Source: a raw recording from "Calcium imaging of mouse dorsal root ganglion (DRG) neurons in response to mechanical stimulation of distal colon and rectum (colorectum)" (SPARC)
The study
The authors image mouse dorsal root ganglia (DRG) ex vivo, still connected to the colorectum, to characterise how colorectal sensory neurons respond to mechanical and chemical stimuli and where they lie.

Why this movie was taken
It is one of many recordings made across ganglia and stimuli, not chosen for what it shows. T13 ganglion, female mouse, 16.7 weeks, saline group. Stimulus, read from the file name: mucosal shear (fluid flow along the colorectal lining; 20-30 ml/min in the record). Onset times are not recorded. VGLUT2 sensory neurons express the calcium sensor GCaMP6f (brighter when calcium rises); widefield. Only a small share of a ganglion's neurons serve the colon. Top: fluorescence as deposited, reduced in size. Bottom: same field, aligned, showing each spot's rise over baseline relative to its surroundings (black none, white 4%), lightly smoothed in space and time; it hides field-wide changes, and focus shifts, movement or debris can light it up. Rings or crescents there when tissue shifts are probably dust. 175 frames, one in 12 kept, about 35 s (timing taken from this mouse's other recordings); brief events can be missed. Scale not recorded.

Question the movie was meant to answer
Do any neurons in this ganglion change their calcium signal during the recording with mucosal shear, and if so which, when and for how long?

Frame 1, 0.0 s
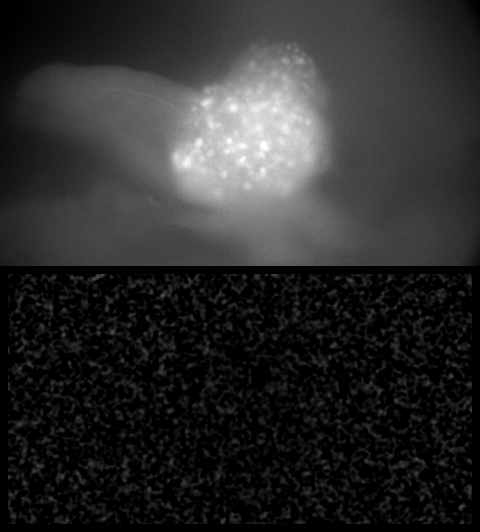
This T13 dorsal root ganglion houses the cell bodies of sensory neurons, each with one axon that splits, sending a branch to the periphery and another to the spinal cord. In other work, thoracolumbar ganglia supply the colorectum mainly through the lumbar splanchnic nerves. Fluid shear along the mucosa should deform endings in or near the lining; if this opens mechanosensitive channels strongly enough, spikes travel up the axon and can invade the soma, where voltage-gated channels admit calcium and GCaMP6f brightens. The recording thus asks which somata receive afferent spikes, and because few neurons here serve the colon, even a real response may involve only one or a few cells, or none.

At this moment the ganglion looks quiet. Dozens of VGLUT2 somata stand out as round spots packed through the ganglion, while the paler tissue joining it is probably nerve or root, carrying axons rather than cell bodies. The brightest somata are not necessarily active: resting brightness also depends on sensor expression, depth and resting calcium, and haze from deeper cells adds to it. The rise-over-baseline map holds only fine speckle inside and outside the ganglion, with no soma-shaped signal. Whether shear has begun is unknown.

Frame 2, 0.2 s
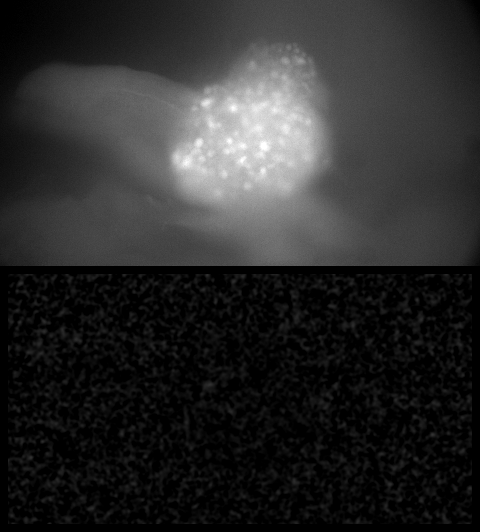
The ganglion's neurons remain at rest as far as this interval can show: no soma rises clearly above baseline, and the bright somata keep the same pattern. Two faint features stand out slightly from the speckle. One is a thin streak along the ganglion's margin on the nerve-like tissue side, beside the cluster of bright somata. Its linear shape following a steep brightness edge fits a tiny tissue shift better than calcium entering a round cell body. The other is a soft, dim patch near bright somata a little further along the same side. It is about soma-sized but barely stronger than the surrounding flicker, so I would not call it a response unless it grows and persists in one cell.

In other neurons, GCaMP6f rises over tens of milliseconds and decays over hundreds or more after spiking, so a real response should be followed by a recognisable decay, or by a sustained rise if firing continues.

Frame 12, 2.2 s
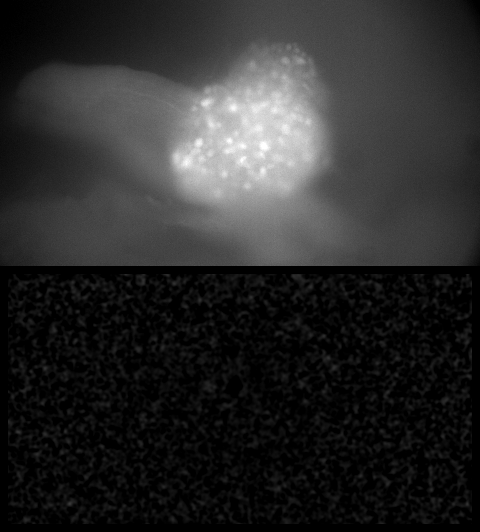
The ganglion's neurons still show no shear-evoked response: across these two seconds no soma rises and then decays as a spike-driven GCaMP6f signal should, and the pattern of resting somata is unchanged. The thin streak at the margin has gone, which fits a small tissue shift.

The dim, soma-sized patch over or beside a bright soma on the nerve-like side is still there. Averaged over the soma it stays weakly raised throughout, near 0.3 to 0.5%, without the growth and decay I asked for. A level this low and flat, present from the first frames, suits a slightly different starting focus, settling tissue or bleaching at a bright cell better than spikes, though a small steady calcium load cannot be excluded. The round dark area farther into the ganglion fits dust on the optics, not inhibition of a neuron.

This quiet could mean that shear has not started, or that any colonic afferents here are silent or below detection.

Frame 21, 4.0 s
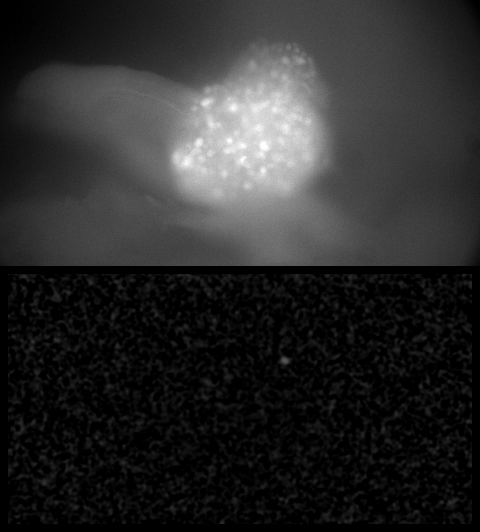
One sensory neuron has probably just taken up calcium, the first convincing candidate in this recording. Between 3.8 and 4.0 s a compact, soma-sized spot emerges from the speckle in the part of the ganglion away from the nerve-like tissue, near the base of its narrower lobe. It reaches about a third of the map's 4% range. Out-of-focus haze dilutes a cell's fractional change, so its true calcium rise may be larger.

The abrupt onset fits one spike or a short burst invading the soma and opening voltage-gated calcium channels. Tissue movement or a focus change should disturb other bright somata and edges too, yet they stay quiet; passing debris is still possible. Decay in the same place would strengthen the case.

A much fainter, broader rise came and went around 2.6 to 2.8 s, farther into the main body on the same side. It only just exceeds the noise, so a deeper, hazier soma with a spike or two is a guess.

Shear could have driven the clear cell, but spontaneous firing would look the same. The weak patch on the nerve-like side persists without growing, making it a poorer candidate.

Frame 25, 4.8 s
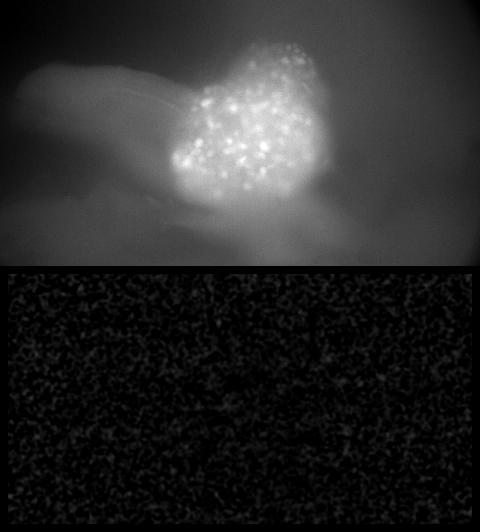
The candidate neuron has now cleared its calcium, giving the decay that was missing and making a real, brief calcium transient the best reading. Its soma stays bright until about 4.2 s, dims in the same place by 4.4 s, is barely above the speckle at 4.6 s and is lost by 4.8 s. A rise faster than the fall, all within roughly a second, fits one spike or a short burst: channels close, then buffers, pumps and intracellular stores remove the calcium while GCaMP6f releases what it bound. Temporal smoothing blurs the exact timing. Drifting debris would be more likely to move than to fade in place.

The neuron did not keep firing detectably, so this is not a sustained response to ongoing flow. A rapidly adapting afferent at flow onset could behave this way, but so could spontaneous firing; repeated events would help only if tied to the stimulus. No other soma joins it, and the weak patch on the nerve-like side has sunk into the speckle.

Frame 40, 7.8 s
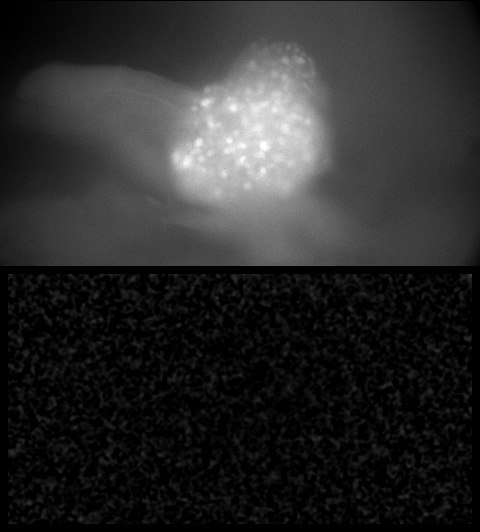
The ganglion's neurons are almost quiet again: for three seconds no soma shows a clear transient, and the candidate cell near the base of the narrower lobe shows no second one. That cell's earlier event therefore stands as isolated so far. If flow is running, neither this neuron nor any other visible one is firing strongly enough to hold its somatic calcium up, which argues against a slowly adapting response here. A rapidly adapting afferent that signalled only flow onset would also fall silent, so this quiet does not separate a stimulus-driven event from a spontaneous one.

One very faint, brief rise appears near 7.6 s at about the site in the main body that flickered near 2.7 s. It barely clears the noise, but its return to the same place makes an out-of-focus neuron firing sparse spikes possible, since each spike admits little calcium and haze dilutes the change. The weak patch on the nerve-like side keeps its low, flat level, which does not look like spiking.

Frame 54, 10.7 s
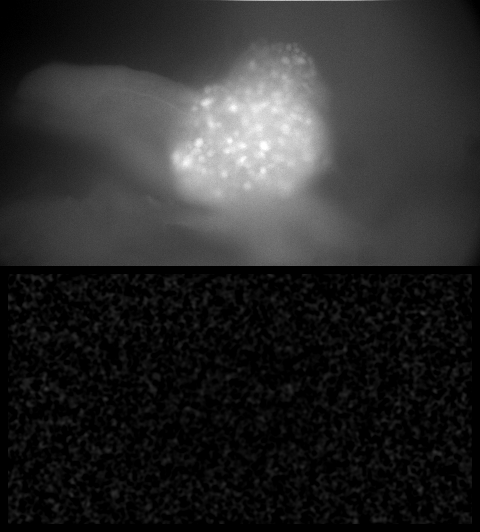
One neuron probably took up a little calcium near the end of this otherwise quiet interval. At 10.3 s a small, faint spot appears in the main body of the ganglion, on the side away from the nerve-like tissue, and by 10.7 s only a dim patch remains there. It reaches roughly a fifth of the map's range, weaker than the transient at 4 s but clearly the strongest signal in these frames.

A single spike, or activity in a deeper soma diluted by haze, could produce such a signal; a slight focus change is possible, but other bright somata do not follow. The spot lies several soma widths from the 4 s candidate, so this is a different cell. It sits where fainter rises came and went near 2.7 and 7.6 s, as if one neuron were discharging sparsely every few seconds, which looks more like background firing than a single response to flow onset. No other soma rises with it, and nothing suggests sustained firing or a population response.

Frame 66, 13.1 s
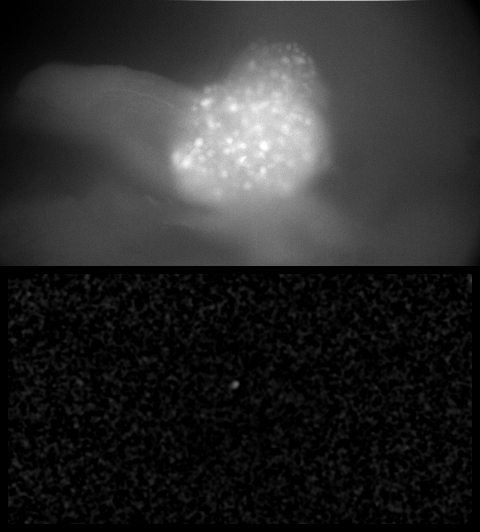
Another sensory neuron, the second clear one, is probably taking up calcium now. A compact, soma-sized rise is barely visible from about 12.3 s, faint at 12.7 s and clear by 13.1 s, at a little under half the map's range. It lies in the main body, near the middle and slightly toward the nerve-like side, so it is a different cell from the candidate at 4 s, which lay farther from that tissue. Spikes reaching this soma and opening its calcium channels would explain the rise. The climb over nearly a second is longer than temporal smoothing alone should spread an abrupt onset, so a train of spikes adding calcium is more likely than one. Neighbouring somata stay quiet, which argues against tissue movement, but decay in place is needed to exclude debris.

The weaker cell that rose at 10.3 s sank into the speckle by 11.1 s, a brief transient of under a second. Cells firing seconds apart, not together, could be afferents with different thresholds or delays to flow, or independent spontaneous activity; without an onset time, shear cannot be assigned as the cause.

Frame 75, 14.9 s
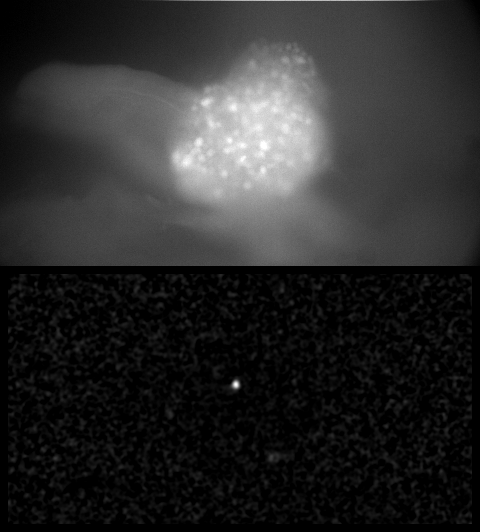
The second neuron is still accumulating calcium, so it is probably firing repeatedly rather than having fired one short burst. Its soma has stayed lit in the same place for over two and a half seconds, climbing from a little under half the map's range at 13.1 s to the 4% ceiling at 14.9 s, with a slight slackening around 14.1 s. If each spike admits calcium before the last load is cleared, the increments sum; the slackening may be a pause in firing or noise. Staying compact and in place makes drifting debris unlikely, even without a decay yet.

This neuron behaves unlike the brief candidate at 4 s. A slowly adapting afferent under continuing flow could do this, but so could ongoing spontaneous discharge. The weak cell seen at 10.3 s brightens faintly again near 13.5 s and clears, so its sparse firing seems unaffected by the second neuron's climb.

By 14.9 s weak patches appear at the ganglion's nerve-side and opposite lower margins, as the tissue moves by about half an image pixel. Movement could add to the neuron's latest gain but not explain its earlier, isolated climb.

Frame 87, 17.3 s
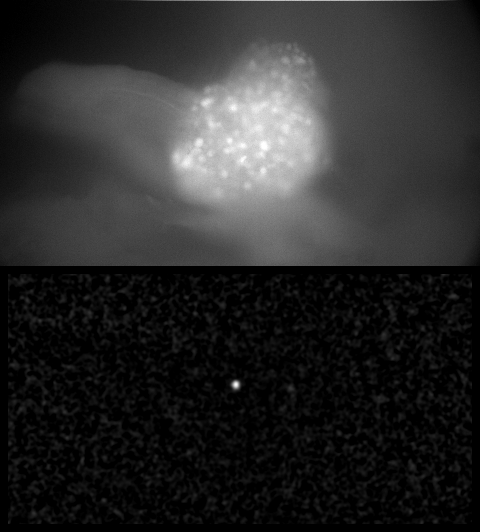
The second neuron is holding its calcium high, so the best reading is sustained or repeated firing, with spike-driven entry roughly balancing clearance by pumps and stores. Its soma stays lit in place throughout, near the top of the map's range, and has now been active for about five seconds. A slight dip near 16.1 s recovers within about half a second; it could be a brief slackening of firing, but it is small enough to be noise. Slow calcium clearance or release from stores could prolong the signal without steady spiking.

The weak patches at the ganglion's margins vanished by 15.3 s while this soma stayed bright, so tissue movement contributed little, if anything, to its signal.

A persistent response to flow is plausible, as is ongoing spontaneous discharge. The faint rise on the side away from the nerve-like tissue at 17.3 s lies where the weak cell rose at 10.3 and 13.5 s, so that neuron is probably firing another spike or two. Its repeats began before the second neuron became active, which points to background discharge rather than recruitment by flow.

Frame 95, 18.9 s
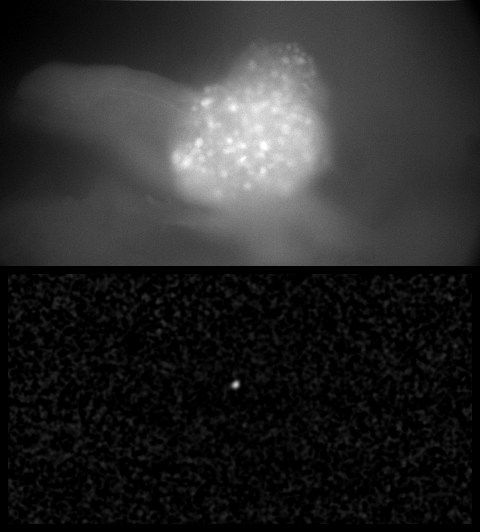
The second neuron is still firing, with another brief slackening. Its soma stays near the top of the map's range until about 18.1 s, dims by roughly a quarter to 18.7 s and has edged up again by 18.9 s, over six seconds after its rise began. The drop is little bigger than the earlier dip near 16.1 s, which recovered, so it is better read as calcium entry faltering for a moment than as the end of the response.

The speed of these dips says something about clearance. The soma can shed a noticeable part of its signal in well under a second, so a passive, slowly draining load is a poor explanation for more than six seconds near the ceiling; continued spikes probably keep refilling it. The signal is slightly lopsided from 18.7 s and the tissue moves by about half an image pixel then, so movement may exaggerate the dip.

The weaker cell that rose at 17.3 s has cleared, and no other neuron joins. Nothing here separates a slowly adapting response to flow from a bout of spontaneous discharge.

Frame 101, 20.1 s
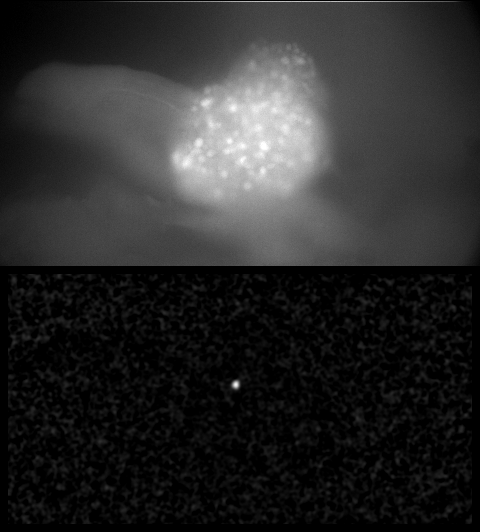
The second neuron is still keeping its calcium high, so its firing has probably continued. The soma brightens from 18.9 s to 19.3 s, slackens slightly around 19.7 s and is near the top of the map's range at 20.1 s, close to eight seconds after its rise began. Fluctuations of this size fit spikes arriving in uneven groups, though some may be noise.

Meanwhile the neuron at the base of the narrower lobe, away from the nerve-like tissue, has had a second transient. A soma-sized rise appears at 19.3 s, peaks near 19.5 s and fades in place by 20.1 s. It lies exactly where the 4 s event did, with the same height, over a third of the map's range, and the same course of under a second, so it is very probably the same cell discharging a similar one or few spikes. Repeats of like size some 15 s apart fit intermittent firing better than a single flow-onset burst. In other recordings of this ganglion, with distension or with shear, brief rises also occur at this site, which favours a cell with background discharge over one driven by this flow.

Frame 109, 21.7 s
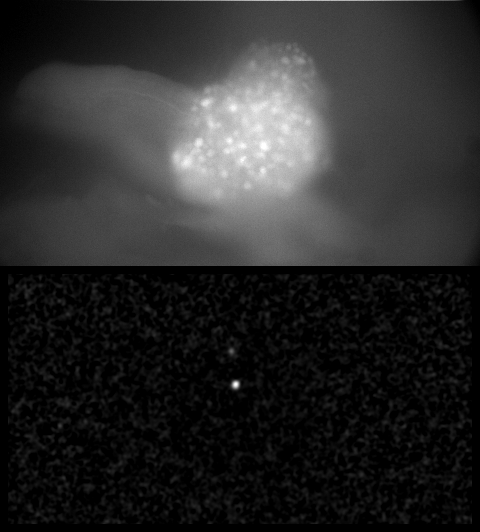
A third sensory neuron may be starting to take up calcium while the second keeps its own high. The new rise is small, round and soma-sized, near the ganglion's margin where the main body meets the narrower lobe, on the nerve-like side, so this is not the 4 s candidate. It is barely a hint at 20.9 to 21.1 s, then grows in place to about a third of the map's range by 21.7 s. Low-rate spikes adding successive calcium loads would explain such a gradual climb, though smoothing blurs its onset. A faint streak in the nerve-like tissue at 21.5 s suggests a slight shift, but it has gone by 21.7 s while this spot strengthens, which favours a cell over movement. Further growth or decay in place is needed.

The second neuron stays at or near the map's ceiling, over nine seconds after its rise began, supporting continued firing. Two active cells could reflect progressive recruitment by flow, or independent spontaneous discharge.

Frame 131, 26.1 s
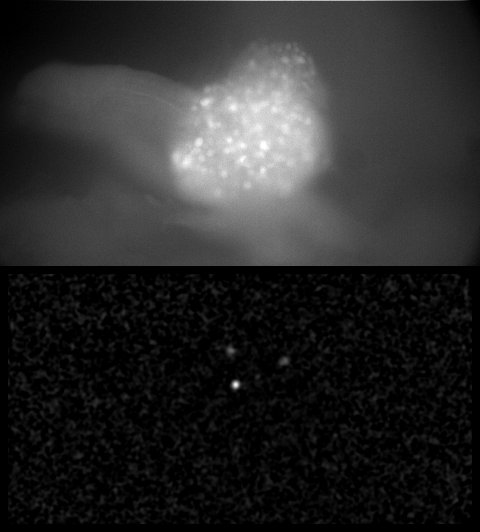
The second neuron is still holding its calcium high, which supports continued firing. Its soma stays at or near the map's ceiling for most of this interval, almost 14 s after its rise began, with a dip near 24.2 s.

The third candidate, at the nerve-side margin, peaks near 21.9 s, loses about half its signal by 22.5 s but stays above the speckle, then climbs again past its first level by about 25.5 to 26 s. A burst followed by more regular low-rate firing would explain this; creeping tissue at the margin is the main rival. Near the base of the narrower lobe, the 4 s candidate has two more brief transients of about its usual height, peaking near 23.3 and 26.1 s, with near-baseline calcium between them. That neuron is firing sporadically, each time probably one or a few spikes.

The third candidate brightens only slightly when the lobe-base cell fires, so strict shared drive is not evident. The tissue jumps by about half an image pixel at 26.1 s, but the lobe-base cell stays lit after the jump has passed. Shear remains possible but unproven as the cause.

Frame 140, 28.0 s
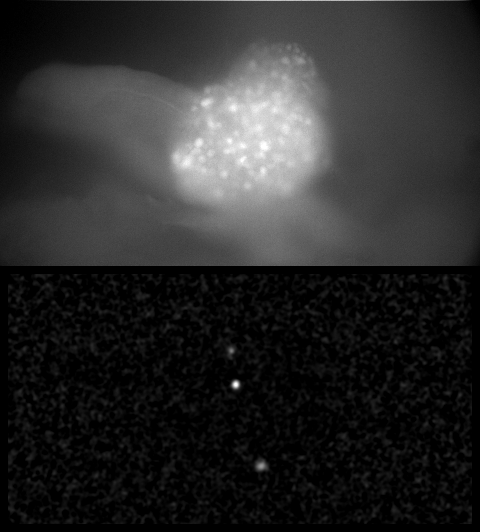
A fourth neuron is probably taking up calcium at the ganglion's margin farthest from the narrower lobe. A soma-sized rise is faint at 26.8 s and builds in place to more than half the map's range by 28.0 s. Repeated spikes adding calcium faster than it is cleared would explain this climb. The site lies close to the tissue edge, but it is more than a soma's width from the brief edge patch at 14.9 s, and the tissue is steady while it climbs. In a distension recording of this ganglion at the same focus, the same spot also rises, for many seconds, and then returns to baseline, so a real soma, slightly deep or out of focus, is the better reading.

The second neuron dips around 26.8 to 27.0 s and is back at the ceiling by 27.8 s, as if its firing slackened and resumed. The cell near the lobe's base clears its calcium by about 27.0 s, another brief transient, while the third candidate stays raised. These different time courses argue against one common tissue shift or strict shared drive, but flow could still engage afferents differently.

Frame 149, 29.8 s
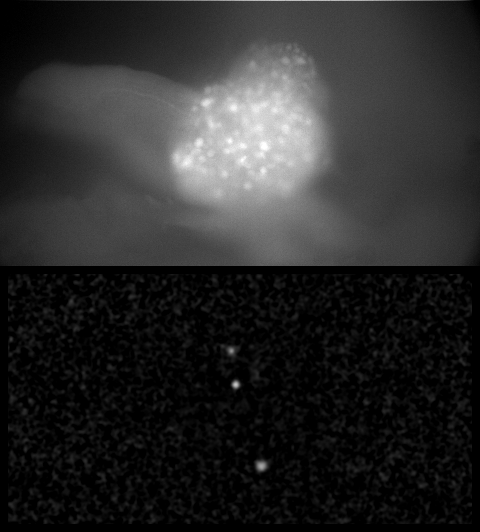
The second neuron is still holding its calcium high, but has probably slowed its firing for a moment. Its soma drops from near the map's ceiling at 28.2 s to roughly two-thirds by 29.0 to 29.2 s, then partly recovers by 29.8 s, over 17 s after its rise began. Losing a third of its signal in about a second shows that this soma clears calcium quickly, so the long elevation needs continuing entry, most simply repeated spikes. Earlier dips of this kind recovered, so I would not call this adaptation or the end of the response.

The third candidate stays raised and strengthens slightly to over half the range, which suggests steadier firing. Its faint sideways extension at 29.8 s could come from a small shift at the margin.

The fourth neuron keeps its calcium up and gains a little, now for three seconds in one place. Its broader, softer outline fits an out-of-focus soma, and its steady hold fits ongoing firing. These cells hold or gain while the second neuron dims, so a common change in drive is not evident. Shear remains unproven as the cause.

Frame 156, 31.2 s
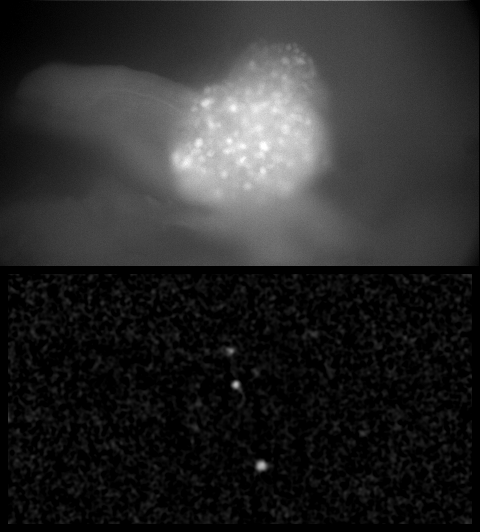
The second neuron is still holding its calcium high, now almost 19 s after its rise began. Its soma recovers to near the map's ceiling by 30.6 s, then eases again, as if a fresh group of spikes refilled it and stopped.

A thin, curved line beside it, hinted at from 30.6 s and clearer by 31.2 s, looks like a stem axon but is not good evidence of one: it follows the rim of a dust ring, and a matching crescent appears at the same time beside a quiet part of the ganglion as the tissue slides sideways by about half an image pixel. Calcium in this neuron's axon is therefore not shown.

The third candidate weakens a little and spreads sideways, which fits the same movement as well as slower firing. The fourth neuron stays raised for over four seconds without decay, consistent with ongoing firing. A faint spot near the lobe's base and another weak rise within the narrower lobe have grown since about 30 s; both are too weak, and too close in time to the movement, to call responses. Nothing here ties this activity to shear.

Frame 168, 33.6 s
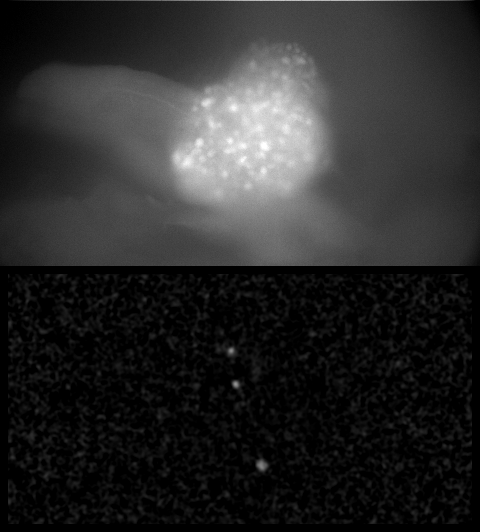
The second neuron now fires less steadily: its soma falls to about 40% of the map's range by 32.4 s, recovers to about three-quarters by 33.2 s and is lower again at 33.6 s. Its recent crests, near 27.8, 30.6 and 33.2 s, are each lower than the last and a little under three seconds apart, as if spikes arrived in weakening groups. It roughly halves between the last two crests in under two seconds, so its calcium clears fast and each recovery needs fresh entry. It still has not returned to baseline some 21 s after its rise began, so any adaptation is incomplete.

The curved line beside the soma persists through 32.4 s, then fades. It behaves like the matching dust crescents elsewhere in the ganglion, which strengthen and fade with it, so it reports tissue sliding rather than axonal calcium. The same shift may make the soma look lopsided.

The third candidate becomes rounder by 33.6 s, supporting continued firing in a soma. The fourth neuron eases slightly, as if entry has begun to lag clearance. A diffuse patch near the lobe's base is too weak to call a transient. Nothing here ties any of these signals to shear.

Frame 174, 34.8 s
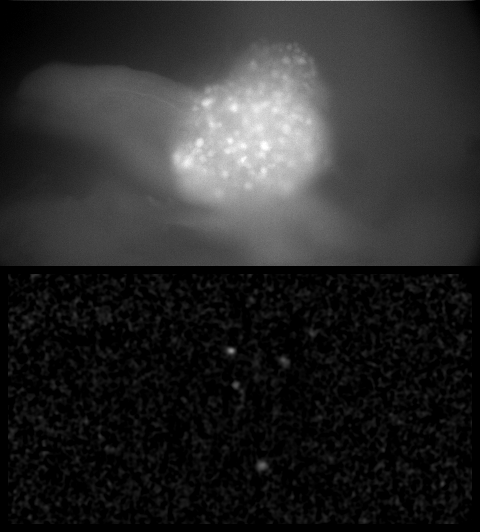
The second neuron is losing calcium as the recording ends, so its firing has probably slowed. Its soma slides from a little over half of the map's range at 33.6 s to about a third by 34.8 s, some 22 s after its rise began. This time it declines without the recovery that followed earlier dips, but it is still above baseline, so the response's end is not captured. The faint curved line beside it reappears at 34.8 s along the same dust rim with the tissue again displaced sideways, so it adds nothing about the axon.

The soma at the 4 s candidate's site brightens abruptly at 34.8 s, probably another spike or brief burst, though its decay goes unseen. The third candidate persists, but looks stretched sideways, so the shift may contribute. The fourth neuron dims by about a third since 33.2 s without clearing, which fits firing that is slowing.

Overall, one neuron shows a convincing sustained rise, another repeated brief transients, a fourth a probable sustained rise, and the third and a faint, sparsely firing cell are weaker. Most somata show no detectable response, and without an onset time, shear cannot be separated from spontaneous firing.

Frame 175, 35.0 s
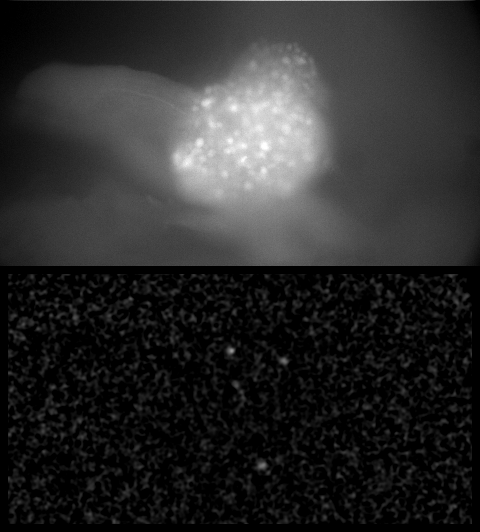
The second neuron has probably lost a little more calcium by the last frame, continuing the slide that began near 33.2 s. Its soma is now only about a third of the map's range and softer in outline, but still above the speckle, so the end of its elevation, over 22 s long so far, is not captured. The curved line beside it stays visible along the dust rim while the tissue remains shifted sideways, so it should not be taken for a calcium-loaded stem axon.

The neuron at the 4 s candidate's site holds its new rise in place and reaches slightly above its earlier heights, which fits a further spike or burst whose decay falls after the recording. The third candidate is round again rather than stretched, supporting a soma over a tissue shift, while the fourth neuron stays raised, well below its peak.

Flicker is stronger across the whole field, probably from less smoothing at the recording's end, so these small differences deserve caution. No additional neuron joins, and nothing new links the activity to shear.

